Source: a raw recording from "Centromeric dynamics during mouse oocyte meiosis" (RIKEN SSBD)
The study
A collection of confocal time-lapses of mouse oocytes, made to follow SUMO, PIAS ligases, Sgo2 and PP2A at centromeres, and centromeric cohesion, during meiosis.

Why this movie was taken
It is one of several similar recordings of oocytes expressing Sgo2-SunTag; no drug or other treatment is stated. Left panel: fluorescence, with Sgo2-SunTag in green and H2B-mCherry (chromosomes) in magenta, as a maximum projection of 10 planes 2.5 µm apart, so depth is lost and objects at different heights can overlap. Right panel: transmitted light, middle plane only. The field is 30 µm wide (0.085 µm per pixel), so only part of the oocyte is seen. There are 141 frames, about 2.1 min apart, from 0 to 293.9 min; the meiotic stage at time 0 is not recorded. One frame is missing and black. Jumps of the whole field are probably the microscope re-centring on the chromosomes. Images are smoothed, with gamma 0.8 and one fixed contrast per channel; a weak channel can show mostly background, and bleaching is uncorrected. The recording was not selected for what it shows and may be uneventful.

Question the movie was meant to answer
Where is Sgo2-SunTag signal found relative to the chromosomes, and do its position and brightness or the chromosome arrangement change over time?

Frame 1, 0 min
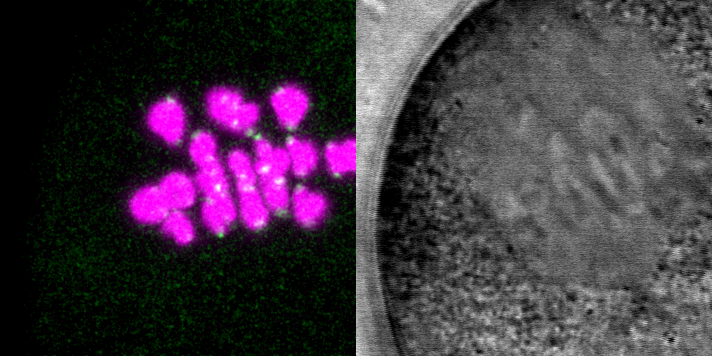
This is a mouse oocyte in meiosis, probably in prometaphase or metaphase of the first division. H2B-mCherry marks some dozen chromatin bodies, several of them elongated, thick and side by side. They look like bivalents, homologous pairs held together by crossovers and arm cohesion. A mouse oocyte has 20, so others probably overlap or lie outside the field. Mouse centromeres sit near chromosome ends, so a bivalent pulled toward two poles should carry its homologous centromeres at opposite tips. Several bodies do have Sgo2-SunTag foci at one or both tips, consistent with that arrangement; foci over the middle of others may be overlapping centromeres or Sgo2 elsewhere on the chromosome.

In other work, Sgo2 recruits PP2A, which keeps Rec8 cohesin dephosphorylated and resistant to separase near centromeres. Arm cohesin can then be cut at anaphase I while sister chromatids stay paired until meiosis II. The recording tests where Sgo2 sits and whether it redistributes.

The chromosomes form a loose band, not a tight plate, and no homologues have visibly separated. In transmitted light they lie in a smooth zone that excludes granular cytoplasm, probably the spindle region, which reaches toward the nearby cortex.

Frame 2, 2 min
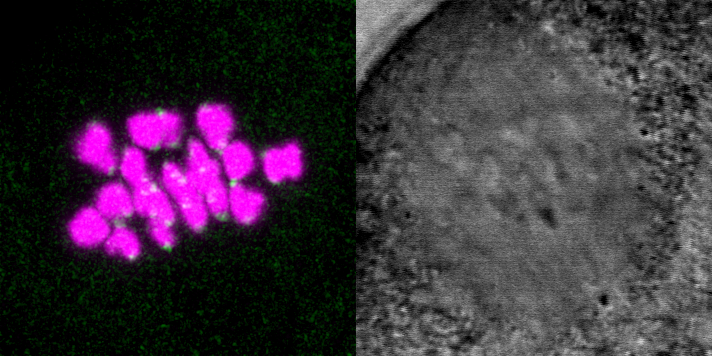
The bivalents keep their neighbours and stay joined, so the oocyte is holding its chromosomes in the same prometaphase- or metaphase-like state. Chromosomes and cortex shift together by several micrometres, as expected from re-centring. Beyond that shift, the chromosome band tilts by a few degrees, with bivalents at its two ends moving in opposite directions. This could be the spindle turning or the whole oocyte rolling; one interval cannot tell which.

Small gaps open between the three bodies at the cortical end of the band, probably bivalents being jostled by microtubule forces or seen at a slightly different angle.

Sgo2-SunTag still marks the tips of several bivalents, and a bright focus now sits between two neighbouring bodies at the other end, where their tips meet. The outlying body, previously cut off by the field, is fully visible and carries weak Sgo2 at its margins. Focus brightness varies individually, without evidence of overall loading or loss.

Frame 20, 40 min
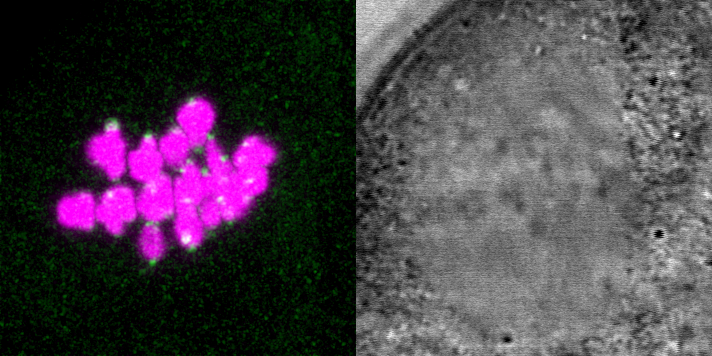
The oocyte holds its bivalents in an already assembled band, in late prometaphase or metaphase I. The elongated bivalents begin slanted, stand roughly parallel and upright by 21 min, then crowd and overlap again. The band swings about 13° one way by 21 min, swings back about 20° by 29 min, and ends close to its starting angle. It stays about 19 × 12 µm throughout, so the group rocks without net turning and neither spreads nor tightens. The rocking could come from the spindle or from the whole oocyte rolling slightly. The outlying bivalent has joined its neighbours, possibly by congression, but projection could also close that gap.

Near the cortex, one rounded bivalent carries a narrow, Sgo2-tipped point from about 27–29 min, clearest now. A small body on the opposite side carries Sgo2 at both ends. Both fit centromeres being pulled outward by kinetochore microtubules while chiasmata hold homologues together, though tension is not measured here.

Sgo2 foci show mostly at chromosome edges as bivalents turn into profile; their number stays level, so there is no sign of net Sgo2 loading. No anaphase separation is visible.

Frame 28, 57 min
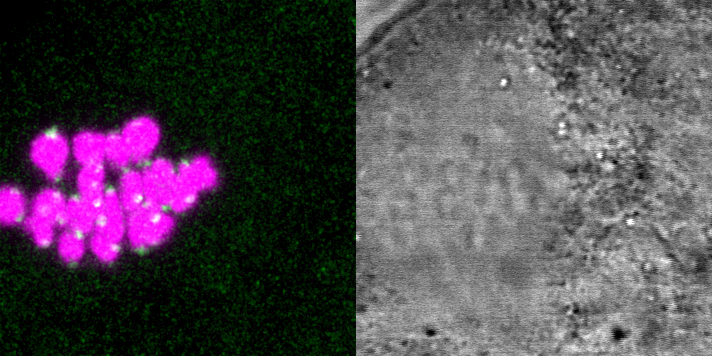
The oocyte is still positioning its bivalents, and the changes are local and partly reversible. Several central bivalents stretch out side by side, clearest at 55 min, with Sgo2-SunTag at opposite tips, as expected if homologous centromeres are pulled toward opposite poles. A gap opens among them at about 50 min and has largely closed by 57 min. The bivalents may lie in a belt around the spindle, and a belt or plate seen obliquely would also give these two projected rows.

The small outlying bivalent rounds up and joins the band. Its H2B signal brightens as it does, so it probably moved in depth as well as congressing. The cortex-facing point noted earlier blunts into an Sgo2-capped end, so that pull relaxed or the bivalent rotated.

The band keeps rocking through roughly 20° without turning for good, and its overall size is unchanged. Sgo2 foci remain at the chromosomes without a consistent brightness trend, and homologues do not separate.

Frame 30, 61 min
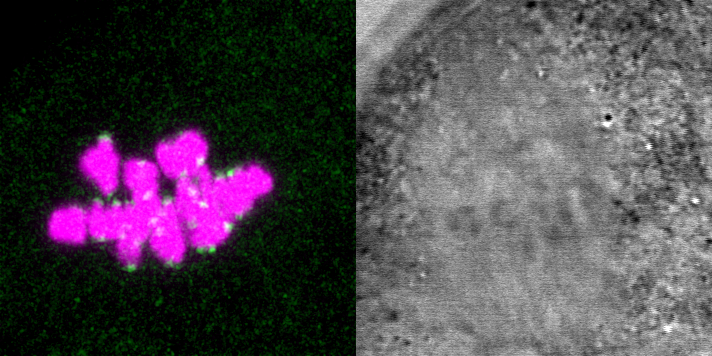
The oocyte still has joined bivalents, in late prometaphase or metaphase I, and repositions them one by one. The clearest change is in the bivalent nearest the cortex. Rounded on top at 57 min, it tapers at 59 min and by 61 min has a narrow Sgo2-tipped point again, with a second, tapered end carrying weak Sgo2 opposite. Its pointed tip has therefore come, gone and returned, which fits fluctuating kinetochore pull against the chiasmata, although rotation in depth could also expose the tip.

In the other row, one small bivalent moves partly into its neighbours while keeping Sgo2 at its outer tip. Sgo2 foci now line the row's two opposite edges, suggesting that several bivalents share a common pulling axis. Two close foci at one edge could be sister centromeres or neighbouring bivalents' centromeres.

The outlying bivalent, now fully in view, shows little distinct Sgo2. Focus brightness elsewhere has no consistent trend, and homologues remain joined. Granular cytoplasm now flanks the clear zone on its cortical side too, possibly because the focal plane shifted with re-centring.

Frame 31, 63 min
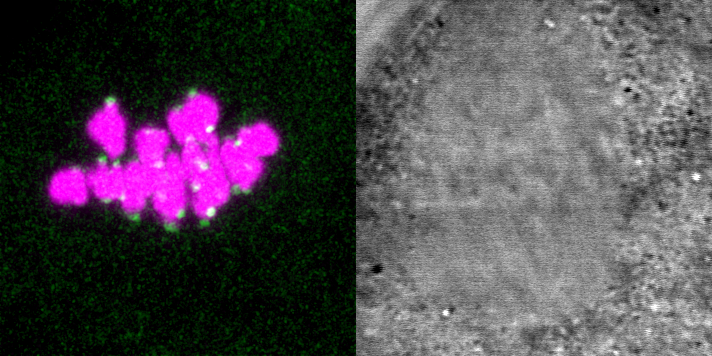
The oocyte is still orienting joined bivalents rather than segregating them, and most of the shift of the whole group is probably re-centring. Sgo2-SunTag now caps several bivalents along one edge of the main row, with matching foci on the opposite edge in places. This strengthens the idea of a shared pulling axis, as expected if homologous centromeres face opposite poles.

The bivalent nearest the cortex keeps its Sgo2-tipped point, so this stretched shape has persisted for another interval. Its opposite end is blunter, and the foci beside it now clearly cap two small projections of the bivalent beneath. The weak Sgo2 I assigned to that end at 61 min may therefore belong to this neighbour. The pair could be sister centromeres or overlapping bivalents.

Within the row, one gap fills as another bivalent comes into view, while a seam opens farther from the cortex, so local rearrangement continues. A few foci brighten, but others do not, which fits changing depth better than general Sgo2 loading.

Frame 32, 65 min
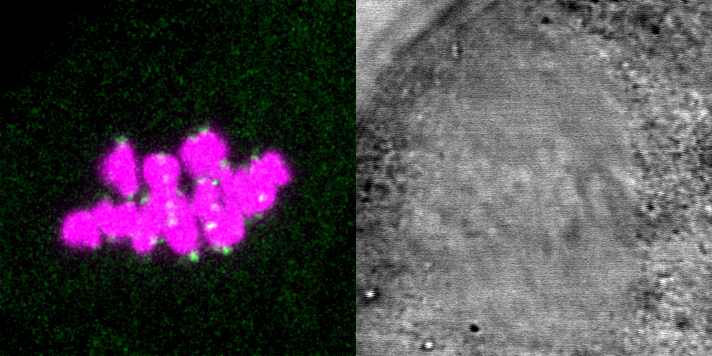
The oocyte is still holding and adjusting joined bivalents, with the whole field shifted again by probable re-centring. Small rearrangements make individual bivalents easier to read. A gap opens in the middle of the group, and an elongated bivalent there now shows a distinct upper end with two close Sgo2-SunTag foci, plausibly its sister centromeres; more Sgo2 lies toward its other end. A slender neighbour also carries Sgo2 at its tip. This is probably the focus that seemed to lie on the rounded bivalent above it at 63 min, while that bivalent carries two foci of its own on its outer edge.

The bivalent nearest the cortex keeps its Sgo2-tipped point, though broader, and Sgo2 also lies close to its opposite end, so it again fits bipolar pull against intact chiasmata. Several foci dim while one on the opposite edge brightens. Streaks newly visible over the bivalents in transmitted light suggest that the focal plane moved, so these intensity changes need not mean Sgo2 loss. Homologues remain joined.

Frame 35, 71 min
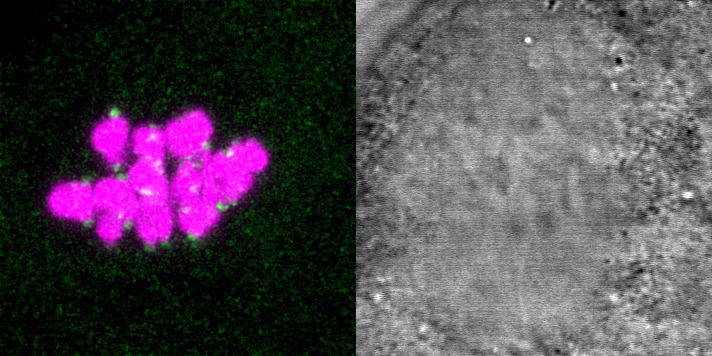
The oocyte is still aligning joined bivalents, and the strongest sign of bipolar pull so far is in the bivalent nearest the cortex. Its body rounds up by 69 min, while its Sgo2-SunTag focus stays out on a small knob beyond most of the H2B signal. By 71 min Sgo2 also marks a faint tapered tip opposite. Opposed kinetochore fibres probably draw out the centromeric ends while chiasmata hold the bulk together.

The main row separates into parallel columns, with a clear seam between the two central ones, so bivalents are packing side by side along the shared axis. A bright Sgo2 bar appears within one column. Foci at a body-to-body junction there at 69 min suggest overlapping centromeres of stacked bivalents rather than Sgo2 on arms.

The large upper bivalent loses its two outer-edge foci by 69 min as its outline changes, and Sgo2 brightens then fades elsewhere. Rotation or depth explains this better than coordinated Sgo2 loss. Homologues remain joined.

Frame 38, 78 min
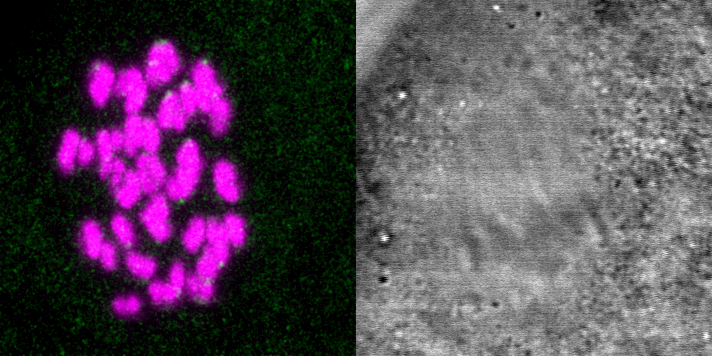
Anaphase I has begun: the bivalents still form one compact group at 73 min, break into many smaller bodies by 76 min, and spread farther along the predicted pulling axis by 78 min. I count roughly 30, plausibly 40 dyads with overlap. The group's length along this axis nearly doubles, from about 12 to 23 µm, so homologues are separating almost synchronously. Separase has probably cut arm Rec8, releasing the chiasmata; centromeric protection should keep sisters paired, though sisters are not resolved here.

Bodies in the middle need not be laggards. If the plate is seen obliquely, inward-moving homologues from its two rows would overlap there.

Sgo2-SunTag foci are still about as bright at 76 min, when homologues have just parted, as at 73 min. By 78 min most have dimmed and the rest sit mainly on leading, poleward tips, as expected for centromeres moving first. This broad drop follows the start of separation by only a couple of minutes, and the diffuse signal around the chromosomes does not fall with it, so general bleaching is an unlikely cause. Sgo2 is probably leaving the centromeres, although changing depth may contribute.

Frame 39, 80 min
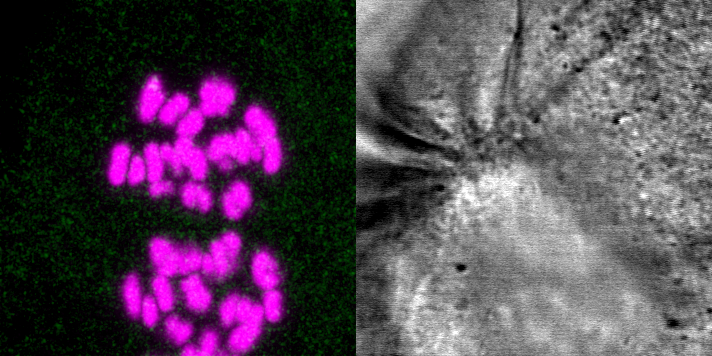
The homologues have now parted into two distinct sets, so anaphase I is well under way across the spindle. The bodies in the middle of the group at 78 min have joined one set or the other, leaving a chromatin-free gap about 1–3 µm wide, which supports overlap or late clearance rather than stuck laggards. Most dyads are still rods roughly parallel to the pulling axis, as expected when kinetochores lead and arms trail. Each set remains deep along this axis, which fits a tilted ring of dyads seen obliquely. The far set runs out of the field, so neither full separation nor a dyad count can be measured.

Sgo2-SunTag now shows almost no distinct foci beyond a faint pair on one leading dyad of the upper set, although its diffuse cytoplasmic signal persists at the same level. This strengthens the case for loss from centromeres, but weak protective Sgo2 could remain undetected.

The cortex has changed abruptly since 78 min. Deep folds converge on a point beside the upper set, several micrometres inside the smooth arc seen before, so the oocyte surface is probably being drawn in to begin polar body formation. In other mouse oocytes the cortex protrudes around the spindle while anaphase progresses (PMC6168559). A small change of imaged plane may exaggerate the folds.

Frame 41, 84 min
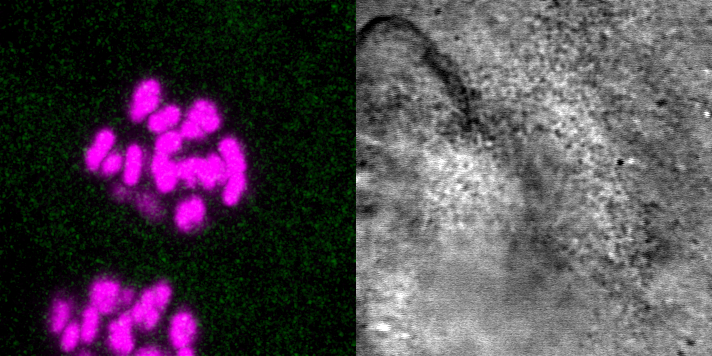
The oocyte is still driving homologues apart in anaphase I, but the movement is slowing. Recognisable dyads in the two sets move about 3 µm farther apart by 82 min, then only about 1 µm more by 84 min. The chromatin-free gap is now nearly 4 µm, and the far set still runs out of view. Dyads largely keep their neighbours and remain condensed, so each set travels as a group. Spindle elongation, with microtubules sliding in the midzone, could do this, but the poles are invisible and kinetochore-fibre shortening may also contribute.

Two trailing dyads of the upper set fade from 82 min, probably leaving the imaged depth rather than losing chromatin. The axis between the sets turns by about 13° between 82 and 84 min, which fits spindle turning or rolling of the whole oocyte.

Sgo2-SunTag forms no lasting foci on either set, supporting centromeric loss below detection.

The cortical folds resolve into a cleft. At 82 min its tip touches the flank of the upper set, with smooth rounded lobes on its outer side and granular cytoplasm beyond it. By 84 min a continuous dark edge runs from the surface to that set, separating granular cytoplasm from a smoother region continuous with the far set. This is probably the edge of a forming polar body around the far set. The cleft meets the cell beside the upper set rather than midway between the sets, so it is not a simple equatorial furrow in this plane.

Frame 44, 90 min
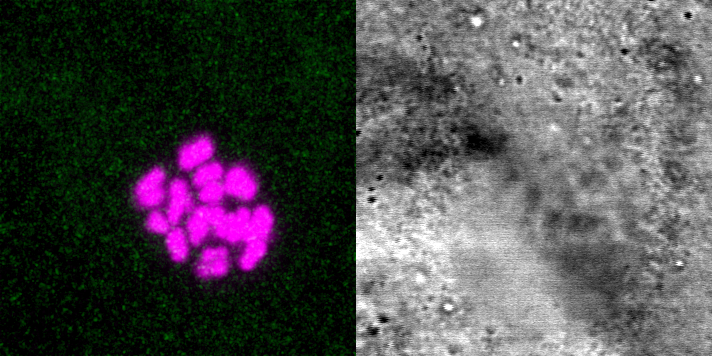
The oocyte is in late anaphase I or entering telophase I. The dyads remaining in view travel as one group, drawing in from about 13 to 12 µm across. Neighbours stay together while the group turns by roughly 10°. Several rods now look shorter and rounder, from compaction at the pole or a more end-on view. The dyads stay condensed, as expected when meiosis II follows without interphase.

The axis to the partner set turns about 9° more by 86 min, so it has swung roughly 20° since 82 min, toward the side where the cortex folded in. This could orient the spindle for polar body extrusion, though rolling of the whole oocyte would look the same. The partner set dims by 86 min, is a smudge at 88 min and is gone by 90 min, through field shift, depth and further separation. The two faded dyads are bright again by 86 min, confirming that they had only left the imaged depth.

Sgo2-SunTag shows no distinct foci, so no centromeric recovery is detectable.

The dark cellular edge still reaches the retained set at 86 min and blurs into a band of dark cytoplasm by 88–90 min. It keeps granular cytoplasm on the retained side and a smooth zone, probably spindle midzone, toward the departed set. That arrangement fits the departed set being pushed into a polar body, but closure of a furrow is not visible.

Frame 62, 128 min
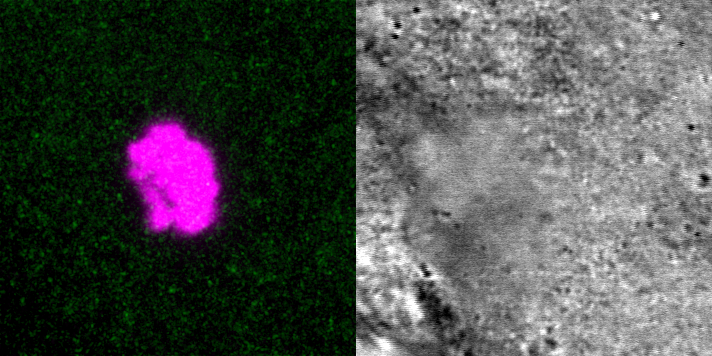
The oocyte has moved into telophase I: the retained dyads gather into one compact chromatin mass, shrinking from about 12 µm across to 8 × 10 µm. Most tightening occurs by 103–109 min, about 30 min after homologues began to part; in other mouse oocytes dense clusters form after about 25 min (PMC6168559). Dyads merge first on the side facing away from the departed set, while the midzone-facing side keeps separate bodies and a hollow that largely fills by 118–122 min. Spindle-pole focusing of leading centromeres, with arms closing up later, would explain this order; an obliquely viewed ring could contribute. Shrinkage in both dimensions favours real clustering. Small clefts remain at 128 min, and no nucleus-like expansion appears.

Granular cytoplasm lies behind this set, while a cell boundary enters view from 97 min on the departed set's side. This is therefore probably the set kept in the oocyte, with the polar body forming on the other side of the midzone.

Sgo2-SunTag shows no foci above background, and the signal over the chromatin is weaker than in the surrounding cytoplasm, where the diffuse pool persists or rises. Sgo2 is thus still being held off the chromosomes rather than simply bleached, and any reloading for meiosis II remains undetected.

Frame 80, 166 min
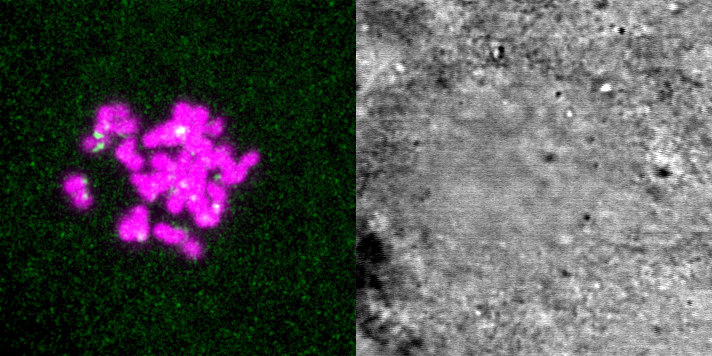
The oocyte has left telophase I and is entering prometaphase II, with Sgo2-SunTag returning to its chromosomes. The chromatin mass stays tight through 134 min, opens clefts by 141–147 min, then scatters quickly by 153 min, reaching about 16 × 13 µm at 166 min. Condensed bodies emerge without any nucleus-like swelling, supporting direct passage into meiosis II. Loosening starts on the side facing the departed set, where dyads merged last. New spindle microtubules probably push and pull dyads apart, and the smooth, granule-poor zone broadens around them, as a forming spindle would cause.

Faint Sgo2 foci appear around 147 min, are clear by 153 min and become more numerous by 166 min. Several lie at dyad edges; two close foci on one body and two along an outlying one could be sister centromeres. Renewed Cdk1 and Bub1 kinase activity may drive this loading. Better exposure of separated dyads could help reveal foci, but their return shows that bleaching alone cannot explain the anaphase loss.

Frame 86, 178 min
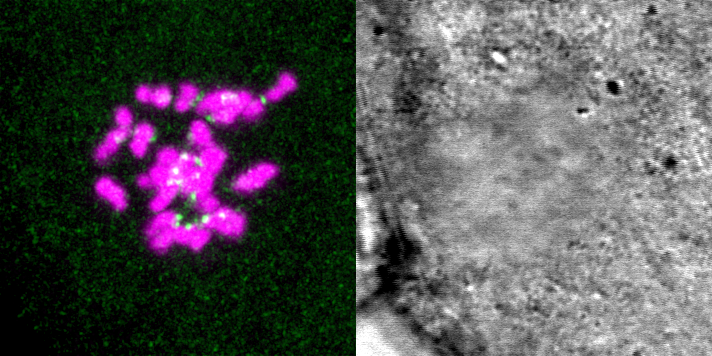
The oocyte is in prometaphase II, with dyads spreading around a forming spindle and many turning their centromeres inward. The group grows modestly, from about 16 × 13 to 17 × 15 µm, but gaps open and rod-shaped dyads separate, most clearly from 174 min. One isolated rod carries Sgo2-SunTag on its inner tip at 172–176 min, while dyads at the lower margin bring their Sgo2-marked ends together, forming an arc of foci by 178 min. Microtubules probably hold the kinetochores near the spindle while chromokinesins or steric exclusion push the arms outward. An obliquely viewed prometaphase belt could look similar, with central dyads overlapping in projection.

Sgo2 foci become sharper and more numerous through 174–176 min, supporting continued centromeric loading, though better exposure contributes. Some fade by 178 min, probably through rotation or depth. Sister centromeres have not visibly parted. More cortex enters view, but polar body identity remains unclear.

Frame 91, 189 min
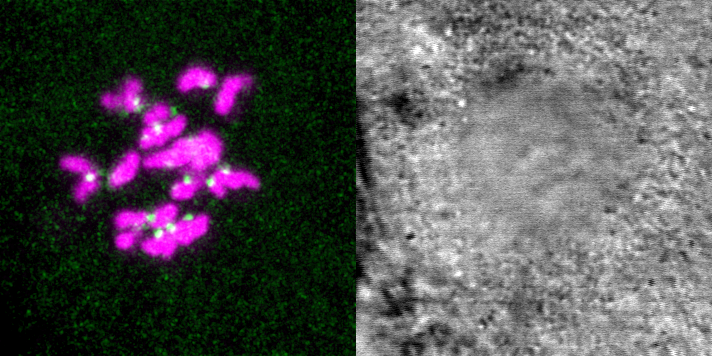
The oocyte remains in prometaphase II, and its dyads now reveal how their sister chromatids are joined. The dyad nearest the cortex looks like a bent rod at first, gains a clear Sgo2-SunTag focus at its bend by 183 min, and opens into a V with that focus at the apex by 187–189 min. A dyad in the upper part of the group takes a similar shape. Mouse centromeres lie near chromosome ends, so these are probably sister arms splaying after arm cohesion was lost at anaphase I, with cohesion surviving at the centromere.

Both apices face the spindle region, supporting inward-held kinetochores with arms pushed outward. The crowded centre loosens, and the lower cluster separates by 187–189 min, keeping several foci within it. The whole group stays about 17 µm across, so dyads are rearranging without forming a plate. One outlying dyad disappears by 189 min, probably through depth. Individual foci flicker, but most visible clusters retain Sgo2. Two foci on the dyad opposite the cortex could be sister centromeres or overlapping dyads.

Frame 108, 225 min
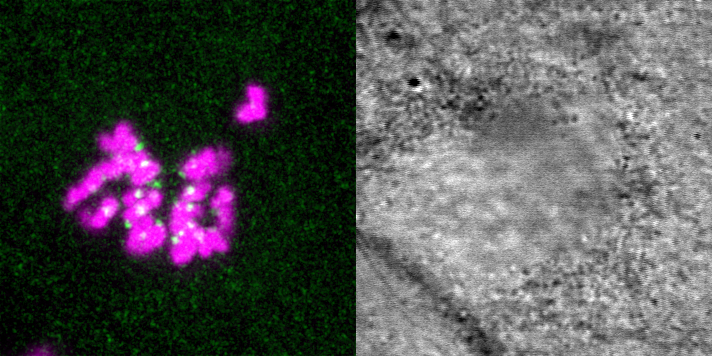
The oocyte is organising its dyads into a hollow belt and drawing it in, while sister chromatids show no sign of separating. The crowded centre opens by 195–202 min, and by 206 min the main group forms a ring of roughly 14 × 16 µm with many Sgo2-SunTag foci toward its inner margin, consistently closer to the hollow than most of the chromatin around them. This strengthens the prometaphase-belt interpretation: microtubules probably hold centromeres against the spindle while arms point outward. The hollow shrinks from 212 min, leaving two clusters with foci along a narrow seam by 225 min. Dyads may be congressing, but the cortical boundary also turns, so rolling of the oocyte could be tilting the belt.

One detached dyad rejoins, while another stays about 1–4 µm outside. That stray carries a clear Sgo2 focus at 204 min, at the bend of its V-shaped body, and again at 208 min, but little between 212 and 218 min. Its centromere therefore comes in and out of view as it turns or shifts in depth, and its delay need not mean that Sgo2 is missing. Sgo2 otherwise persists, without an evident overall trend.

An H2B patch comes into view from about 208–210 min beyond the cortical boundary. It is probably polar body chromatin, the departed set, which would largely settle the polar body's position.

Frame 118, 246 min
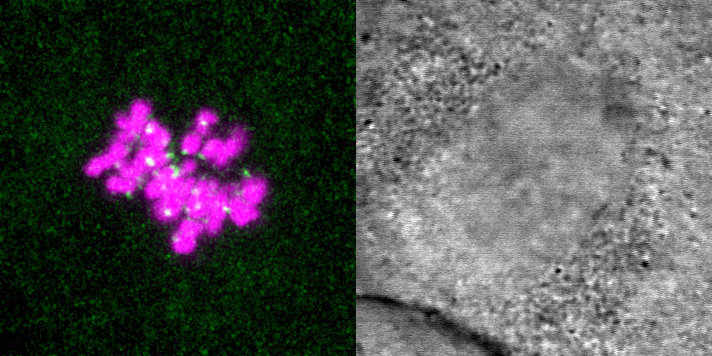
The oocyte is in prometaphase II and recovers its stray dyad, while the rest of the belt consolidates. The stray shows two Sgo2-SunTag foci about 0.8–1 µm apart at 229 and 233 min; because it lies alone, these are plausibly its own two sister centromeres. By 235 min it has one bright focus on the tip facing the group. It then closes a gap of more than 3 µm to its nearest neighbour within roughly 4 min, touches it by 239–241 min and sits among the upper dyads by 246 min. A centromere-facing approach at this speed fits microtubule-driven congression, though motor and fibre are unseen and depth is lost.

The two clusters merge from 231 min into an oblique band with several foci along its inner seam. It remains about 14–15 µm long with ragged edges, and a small body projects from its lower margin at 246 min, so no metaphase plate has formed. Sgo2 foci flicker individually without a general loss, and sister chromatids have not visibly separated, consistent with protection still in place.

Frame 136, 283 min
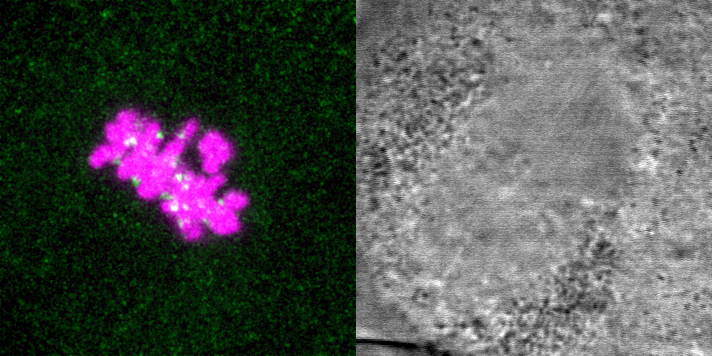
The oocyte is flattening its dyads from a ragged belt toward a metaphase II plate, though the plate is unfinished. The band narrows from roughly 11 to 9 µm while staying about 14 µm long, so it is thinning rather than shrinking overall. Progress is uneven: rods splay from its lower margin at 258 min, then draw in, giving a tighter margin by 283 min. One slender rod and a rounded cluster remain on the opposite side; the cluster looks almost detached, perhaps because of projection.

The granule-free zone runs across the band and extends to both sides, suggesting a spindle with its long axis perpendicular to the forming plate. Kinetochore microtubules are probably pulling the dyads toward its equator.

Sgo2-SunTag foci persist, many now within the band. Several lie in close pairs at 277–283 min and could be sister centromeres, but foci this crowded in projection would fall that close together largely by chance, so the pairs do not show biorientation. The sisters have not separated, and Sgo2 is not being lost as it was at anaphase I. In other work, unfertilised mouse oocytes arrest at metaphase II.

